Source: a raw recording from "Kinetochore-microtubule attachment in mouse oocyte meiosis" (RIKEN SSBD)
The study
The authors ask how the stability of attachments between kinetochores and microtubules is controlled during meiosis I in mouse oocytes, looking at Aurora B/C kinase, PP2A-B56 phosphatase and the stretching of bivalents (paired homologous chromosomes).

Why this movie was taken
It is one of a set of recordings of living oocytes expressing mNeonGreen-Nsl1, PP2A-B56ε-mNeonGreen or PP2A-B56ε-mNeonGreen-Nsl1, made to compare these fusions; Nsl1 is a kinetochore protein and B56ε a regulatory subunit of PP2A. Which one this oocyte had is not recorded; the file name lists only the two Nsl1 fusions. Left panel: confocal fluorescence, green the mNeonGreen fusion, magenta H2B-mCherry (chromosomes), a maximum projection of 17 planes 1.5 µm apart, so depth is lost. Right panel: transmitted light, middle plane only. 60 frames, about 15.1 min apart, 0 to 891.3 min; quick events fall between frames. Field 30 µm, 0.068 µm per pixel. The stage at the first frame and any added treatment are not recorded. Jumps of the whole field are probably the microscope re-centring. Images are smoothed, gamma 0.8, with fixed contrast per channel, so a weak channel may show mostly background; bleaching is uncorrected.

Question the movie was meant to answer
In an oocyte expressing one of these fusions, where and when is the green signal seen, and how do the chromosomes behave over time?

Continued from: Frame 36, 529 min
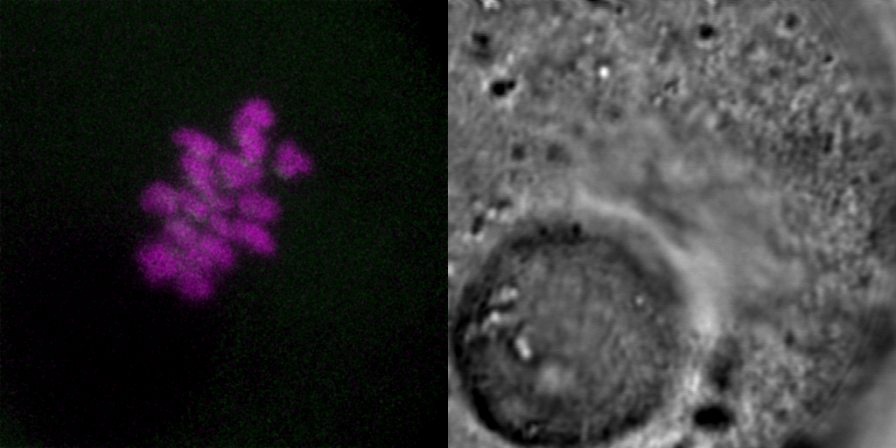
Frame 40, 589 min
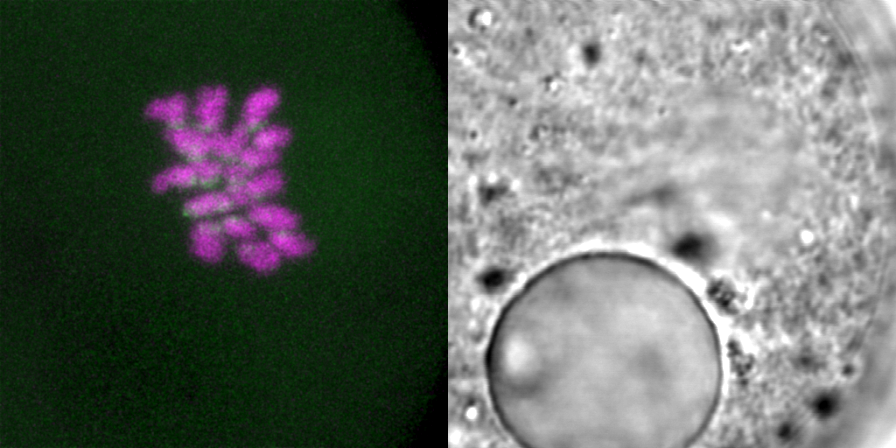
The oocyte is holding its chromosomes in an unsteady metaphase II array. Several left the array on both sides by 574 min, and by 589 min they had rejoined a band about 12 µm long and mostly 8-10 µm deep, many elongated side by side across it. Attachments being lost and regained would explain this back-and-forth, although tilting may contribute. The two rough columns at 559 min were not separating sister chromatids: H2B-mCherry resolves only about 17-18 bodies, and the gap closed again.

Striations fanning through the organelle-poor zone at 559 min run roughly along the length of the chromosomes, supporting a bipolar spindle.

The mNeonGreen fusion has strengthened on the chromosomes and forms short bars at their middles and along their flanks, rather than the paired tip foci of metaphase I. Sister chromatids joined at the centromere would place it there. In human cells B56ε is one of the isoforms that collect at the Sgo2-marked centromere (PMC6398977), so a fusion containing B56ε would fit. The cytoplasmic haze rises too, but transmitted light also brightens, so that part is probably optical; the chromosome signal rises more than H2B-mCherry does. The smooth body remains about 15 µm across.

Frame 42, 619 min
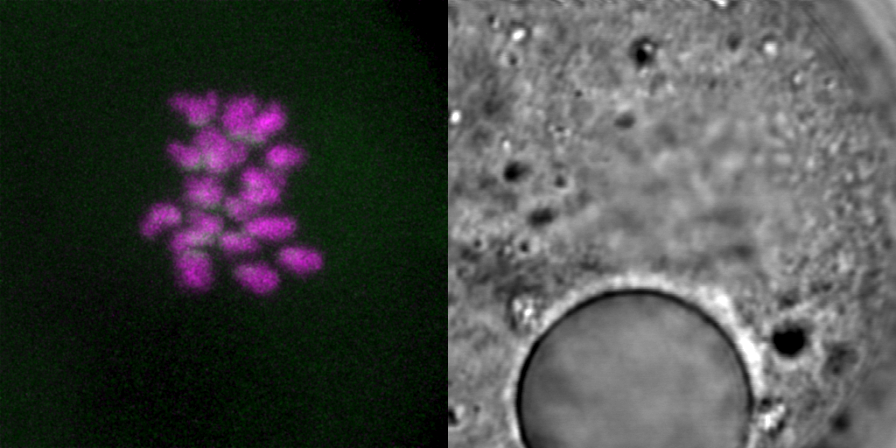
The oocyte remains in metaphase II, and its array is loosening again without sister chromatids separating. By 604 min the tight band had parted into looser groups with a gap at one end; by 619 min the gap had partly filled, but three chromosomes stood apart, one on one side and two on the other. H2B-mCherry still resolves only about 17 bodies, with no movement into two sets. Many that lay elongated side by side at 589 min now look more variably oriented. Attachments lost and regained, relaxing tension between sister kinetochores, could explain this, although tilting would also change their shapes.

The organelle-poor zone persists around the chromosomes, but its striations are no longer clear, so spindle order cannot be judged.

mNeonGreen bars still mark the middles and flanks of many chromosomes, consistent with sister centromeres. They stay nearly as strong over the chromosomes as at 589 min although transmitted light and the cytoplasmic haze fell back, so the fusion's increase there since 529 min is real and not only optical. The smooth body stays about 15-16 µm across.

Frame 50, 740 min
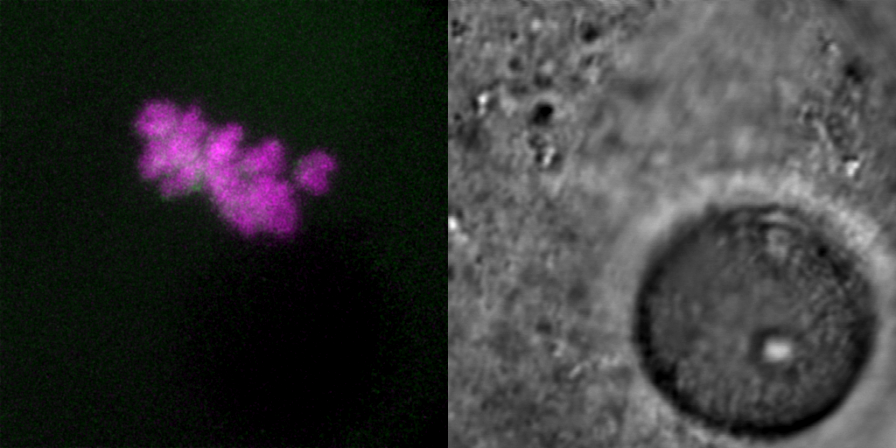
The oocyte has drawn its chromosomes back into a compact metaphase II plate about 12 h after envelope breakdown. Many already lay elongated and parallel at 634 min. One rod-like outlier, aligned with its neighbours, stood clear of the band at 665 min and had come back to its edge by 680 min. By 725 min elongated chromosomes crossed the array at roughly right angles, and by 740 min most formed a plate about 13 by 6 µm, with one body apart at one end. Sister kinetochores regaining attachments to opposite poles would explain this; some narrowing may be tilt. Oocytes normally arrest at metaphase II until fertilisation (PMC7072534), so the absence of anaphase is expected here and needs no checkpoint failure or damage.

mNeonGreen bars mark the chromosome middles and gaps at 634-725 min, then blur together as the plate tightens and overlaps in projection.

The rounded body, still about 16 µm wide and excluding mNeonGreen, appears almost surrounded by cytoplasm, favouring a vacuole or injected oil droplet over a separate fragment. It overlaps one end of the plate in projection, so could physically hinder the spindle.

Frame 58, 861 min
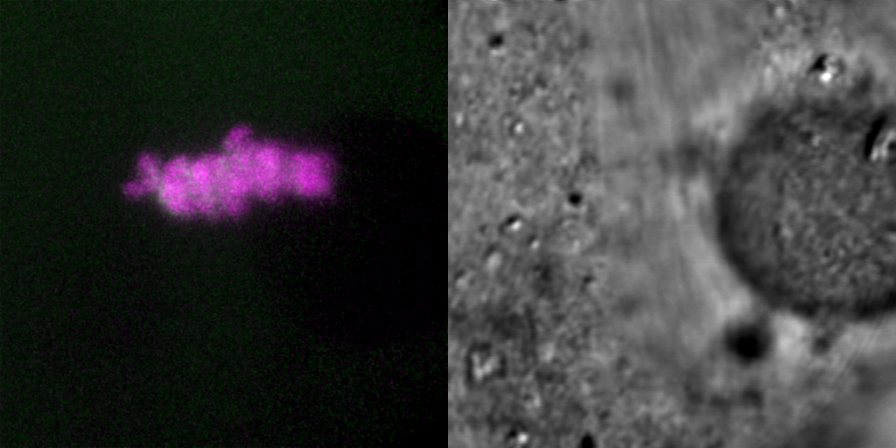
The oocyte is holding a bipolar-looking metaphase II spindle, more than 8 h after anaphase I. Its chromosomes lined up elongated and parallel by 786 min, loosened by 801 min with bodies straying from both faces, and realigned by 816 min. By 846-861 min they had packed into a plate about 14 by 5-6 µm, with one chromosome protruding from a face and another trailing at one end. This repeat within 15-30 min fits kinetochores losing and regaining attachments during the arrest, though rocking of the spindle could contribute.

Striations, probably microtubule bundles, now run through a long organelle-poor zone roughly at right angles to the plate and bend along the vacuole-like body. That body has shifted from one spindle half toward the equator. The plate tightened beside it, weakening my suggestion that it hinders alignment.

The mNeonGreen signal lies along the plate well above the cytoplasmic haze, and is stronger there than at any time before anaphase. It fades where the plate overlaps the smooth body, probably because that body blocks or distorts light. Single sister centromeres can no longer be told apart in this edge-on view.

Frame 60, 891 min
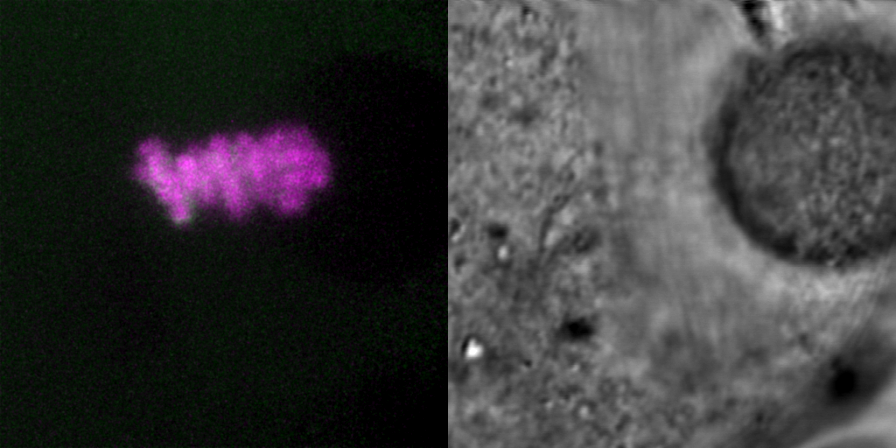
The oocyte ends the recording in metaphase II, with an aligned plate about 9 h after anaphase I. The chromosome protruding from one face at 861 min was no longer distinct by 876 min, and the trailing end body, partly set off by a cleft at 876 min, had closed up with the plate by 891 min. The plate is now about 13.5 by 6 µm, with many chromosomes elongated side by side across it, as expected if sister kinetochores are attached to opposite poles. One oblique chromosome at the end, about 6 µm long, still shows uneven alignment. Straight striations at right angles to the plate keep supporting a bipolar spindle. Holding here without anaphase II is the normal arrest that awaits fertilisation, so it gives no sign of failure.

The vacuole-like body has moved level with the equator without enlarging or visibly disrupting the plate.

mNeonGreen fusion still covers the plate above the cytoplasmic level and is strongest on the oblique chromosome, fitting centromere or kinetochore binding. Its movement from bivalent tips to the anaphase midzone and back to the chromosomes favours a fusion containing B56ε, but not whether Nsl1 was also attached.

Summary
This mouse oocyte completed meiosis I and arrested in metaphase II while recorded. At 0 min its nucleus was intact; by 15 min the envelope and nucleolus were gone. Chromatin condensed, and bivalents separated from 45 min. By 151-181 min they formed a prometaphase belt around an empty core, probably held there by the unlabelled early spindle. The belt then tilted, and from about 227 min bivalents elongated as though kinetochores were pulling homologues toward opposite poles; most had reached a band by 302 min.

Between 317 and 332 min the homologues separated: H2B-mCherry in view fell by nearly half, and a bright mNeonGreen ring appeared beside the remaining set, then shrank by 347 min as furrow-like crevices formed. The other set and the polar body were not clearly imaged. The chromosomes clumped until 378 min, came apart, scattered by 408-423 min in prometaphase II, and formed a plate by 468 min. The plate then loosened and tightened repeatedly, though tilt contributed. Striations support a bipolar spindle in both divisions. The oocyte ended at 891 min with an aligned metaphase II plate.

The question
The movie answers most of it. The mNeonGreen fusion was excluded from the nucleus at 0 min. Kinetochore foci appeared faintly at 60-91 min and rose to about 35-40 by 166-272 min, first on the spindle-facing side of the belt, then at opposite bivalent tips. In anaphase I they faded, and the fusion gathered in the ring, probably the spindle midzone, which contracted into a midbody and was nearly gone by 393 min. In meiosis II it returned weakly, then grew stronger as bars at the middles and flanks of chromosomes, as expected for sister centromeres. A sister oocyte of the set showed the same midzone signal and bars; two others, with bright foci already in the intact nucleus, lacked the midzone ring, and the one that kept a meiosis II plate in view showed dots rather than bars. This favours a B56ε-containing fusion here, with or without Nsl1, but is not proof.

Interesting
The fusion moved from kinetochores to a midzone-like ring within one 15 min interval. The ring's place and contraction are clear; its identity is inferred. In other cells PP2A-B56 acts with KIF4A at the anaphase central spindle (PMC7108865). Labelled microtubules or PRC1, and a B56ε mutant unable to bind its partners, would test this.

Homologues parted about 5.3 h after envelope breakdown. The two oocytes with midzone signal separated at roughly 320-330 min of recording and the two without at roughly 410-435 min. Faster anaphase from extra kinetochore phosphatase is a guess from four cells; known constructs, matched expression and a cyclin B1 or securin reporter would test it.

Meiosis II chromosomes went from scattered to aligned in about 45 min (423-468 min), then kept loosening and realigning during the arrest. The movement is clear, its cause is not; tracked kinetochores and cold-stable fibre assays would separate detachment from spindle rocking. The smooth body, 15-16 µm wide, was present before anaphase and is probably a vacuole or injected oil droplet; an uninjected control would tell.

